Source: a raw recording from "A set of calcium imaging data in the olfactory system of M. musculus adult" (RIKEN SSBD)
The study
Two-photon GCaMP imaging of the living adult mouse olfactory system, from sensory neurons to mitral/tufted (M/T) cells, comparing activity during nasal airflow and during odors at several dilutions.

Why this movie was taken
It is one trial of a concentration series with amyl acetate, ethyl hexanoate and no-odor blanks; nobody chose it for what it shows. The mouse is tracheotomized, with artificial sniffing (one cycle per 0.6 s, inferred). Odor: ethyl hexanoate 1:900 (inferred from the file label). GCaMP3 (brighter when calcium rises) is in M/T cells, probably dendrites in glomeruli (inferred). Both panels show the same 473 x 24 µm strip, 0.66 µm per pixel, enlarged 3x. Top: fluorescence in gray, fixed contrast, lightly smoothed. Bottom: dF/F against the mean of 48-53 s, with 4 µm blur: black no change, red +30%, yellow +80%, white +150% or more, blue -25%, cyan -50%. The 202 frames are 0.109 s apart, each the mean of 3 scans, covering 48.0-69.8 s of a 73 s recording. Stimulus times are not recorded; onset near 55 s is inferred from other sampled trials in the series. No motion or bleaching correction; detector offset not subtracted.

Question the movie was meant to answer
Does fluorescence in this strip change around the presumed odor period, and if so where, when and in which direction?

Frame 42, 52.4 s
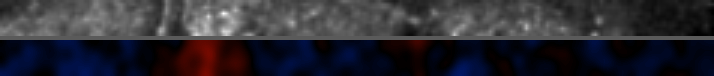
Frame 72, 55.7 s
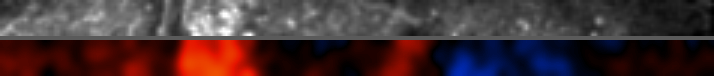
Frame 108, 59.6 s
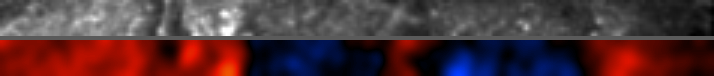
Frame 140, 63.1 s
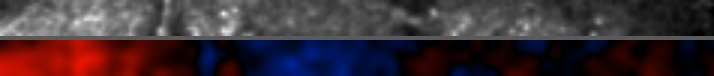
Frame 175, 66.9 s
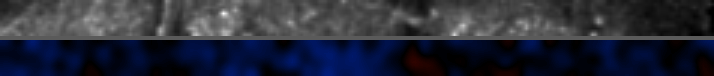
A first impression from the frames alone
Suppression is well developed one sniff before the strong excitation in the strip, and lifts while the tufts before the first gap are still active. The frames show this group clearly below baseline by 55.4 s, after missing its 55.1 s crest. At that time tufts past the first gap are only modestly raised and those before it are still at or below baseline. At about 61.0 s the group recovers within about 0.2 s while tufts before the first gap are still climbing to their largest crests. Those tufts therefore cannot be the main source of the inhibition. The timing fits a drive that follows the odor directly, such as periglomerular or short-axon cells recruited by more sensitive glomeruli outside the strip, the patch past the first gap, or reduced sensory input to this glomerulus. That inhibition can be recruited at lower drive than output-cell excitation is established as a possibility; that it happens here is inference.

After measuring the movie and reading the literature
Much of the strip skips one sniff
In all four odor trials, but not in the one blank, over half of a strip of mouse olfactory bulb missed one airflow-driven brightening as the odor began; its two ends then lit up, while one group stayed low until about odor end in the ethyl hexanoate trial.

What is missing comes first. There is no nasal pressure or valve record, no sensory-axon imaging and only one blank, so the cause cannot be tested here. One result also runs against an odor-specific reading: the suppressed group has a weak rise in the blank at the same moment (0.26 of normal).

Without odor, artificial sniffing makes output-cell tufts in this strip brighten every 0.6 s. The first reader saw one group, beyond the main dark gap, go dark one sniff before the left-hand tufts lit up, then recover while those were still climbing. In the ethyl hexanoate trial that timing is real. The group misses its 55.18 s crest (z -3.7), stays near -12% with almost no sniff rhythm, and rises from -15% to -2% between 60.80 and 61.01 s, before the left tufts peak at 61.88 s. It sags once more before full recovery. In the three amyl acetate trials its crest also falls below every earlier one, weakly in one and after drift in another.

The onset is not special to this group. Measured from the preceding trough, the left and right ends of the strip miss the same crest in 4 of 4 odor trials and not in the blank, then are excited one sniff later. The middle misses it in 3 of 4. Dividing the strip into 33 equal bins, without chosen regions, 18 to 24 miss that crest in odor trials, against 6 in the blank, whose worst sniff reaches 11.

So the left tufts do not start the suppression; this part of the reader's argument stands. The patch past the first gap is a doubtful source: the dip leads it in two trials, and its spontaneous burst in the blank leaves the group unchanged. Odor-recruited inhibition, loss of sensory drive, or a brief airflow change from a valve all remain possible.

Could processing produce it? Each frame averages three scans, which limits timing to about 0.1 s and could blur a 1-3 frame order, but cannot remove a crest from some places while others brighten. Gray values were inverted from 8-bit images with smoothing, and the detector offset was not subtracted, so percentages are approximate. The excerpt begins at 48 s, giving only 10-11 baseline sniffs. Estimated shift at onset is at most 0.25 display pixel. Bleaching is too slow.

The nearest paper opened, PMC12236928, shows later glomeruli suppressed by earlier ones within a sniff; PMC8059884 attributes suppression mostly to less glutamate. Only the shared one-sniff loss may be new, and the source paper could not be read.

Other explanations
1. Airflow or pressure change at valve switching (about 40% for the common dip). For: one sniff, several regions, the same sniff number in all odor trials; S's small dip in the blank at the same time; raised modulation near 61.1-61.4 s in the amyl acetate trials (1.62, 1.23, 1.36). Against: A, Mid and Right keep their crest in the blank, which counts only if the blank switched a valve (unknown); S stays low about 6 s.
2. A causes S's suppression (under 5%): A misses the same crest and peaks after S recovers.
3. B causes it (about 15%). For: B and S share onset and offset in the main movie. Against: the dip starts before B's rise in Aa300 and Aa100; a spontaneous 31% B burst in the blank leaves S at 0.0%; B stays high at 61-62 s in amyl acetate trials while S partly recovers. Onsets are threshold-dependent because B is noisier.
4. Reduced sensory input to S, as PMC8059884 would favor: open.
5. Missed excitation followed by calcium decay versus active inhibition: not separable with GCaMP3.
6. Chance: a joint A and Right miss is rare (0 of 10-11 pre-odor sniffs in each movie, 0 of 35 in the blank) but occurs once more in Aa100, during odor.
7. Motion, bleaching, gain: see full report; unlikely at onset.

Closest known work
Nearest opened: PMC12236928 (passages). Same: M/T cells of later glomeruli are suppressed by earlier ones, after about 30 ms, for over 180 ms. Differs: within one sniff; no loss of an airflow-driven crest in regions excited one sniff later.
PMC8059884 (opened, passages). Same: odor-suppressed M/T tufts. Differs: suppression nearly always matched by less glutamate, arguing against lateral or feedforward inhibition.
PMC11908152 (opened, passages): suppressed M/T glomeruli, suppression scaling with population excitation; no sniff-resolved onset order in what I read.
PMC3610170 (opened, passages): sniff-linked M/T imaging and a bulb-wide common signal; no missed sniff in what I read.
PMC6367436 (opened, search terms gave no match; abstract says lateral inhibition is scarce). Not opened: PMC6565375, PMC6030445, PMC3027679.
Left as possibly new: only the one-sniff loss shared by A and Right before their excitation.

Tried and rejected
The two-sided modulation of A, Mid and Right (-0.01, 0.04, -0.08, -0.47) is dropped as main evidence: it includes the following trough and counted Mid in Aa100 as missing when it was rising. By the same measure the main movie also shows low values later (0.02-0.49 from about 56.4 to 61.2 s), partly from changed crest timing, so 'one sniff only' does not hold for the three-region average. Mid in the main movie has many later low rises, consistent with its later decline. Script error in a check, rerun as a check. A further movie was refused. Slow B-S correlation is inconsistent (0.43, -0.03, 0.29). S's threshold onset in Aa100 (54.4 s) is drift and was not used. The blank's S also sags 5-8% near 55.3-55.5 s.

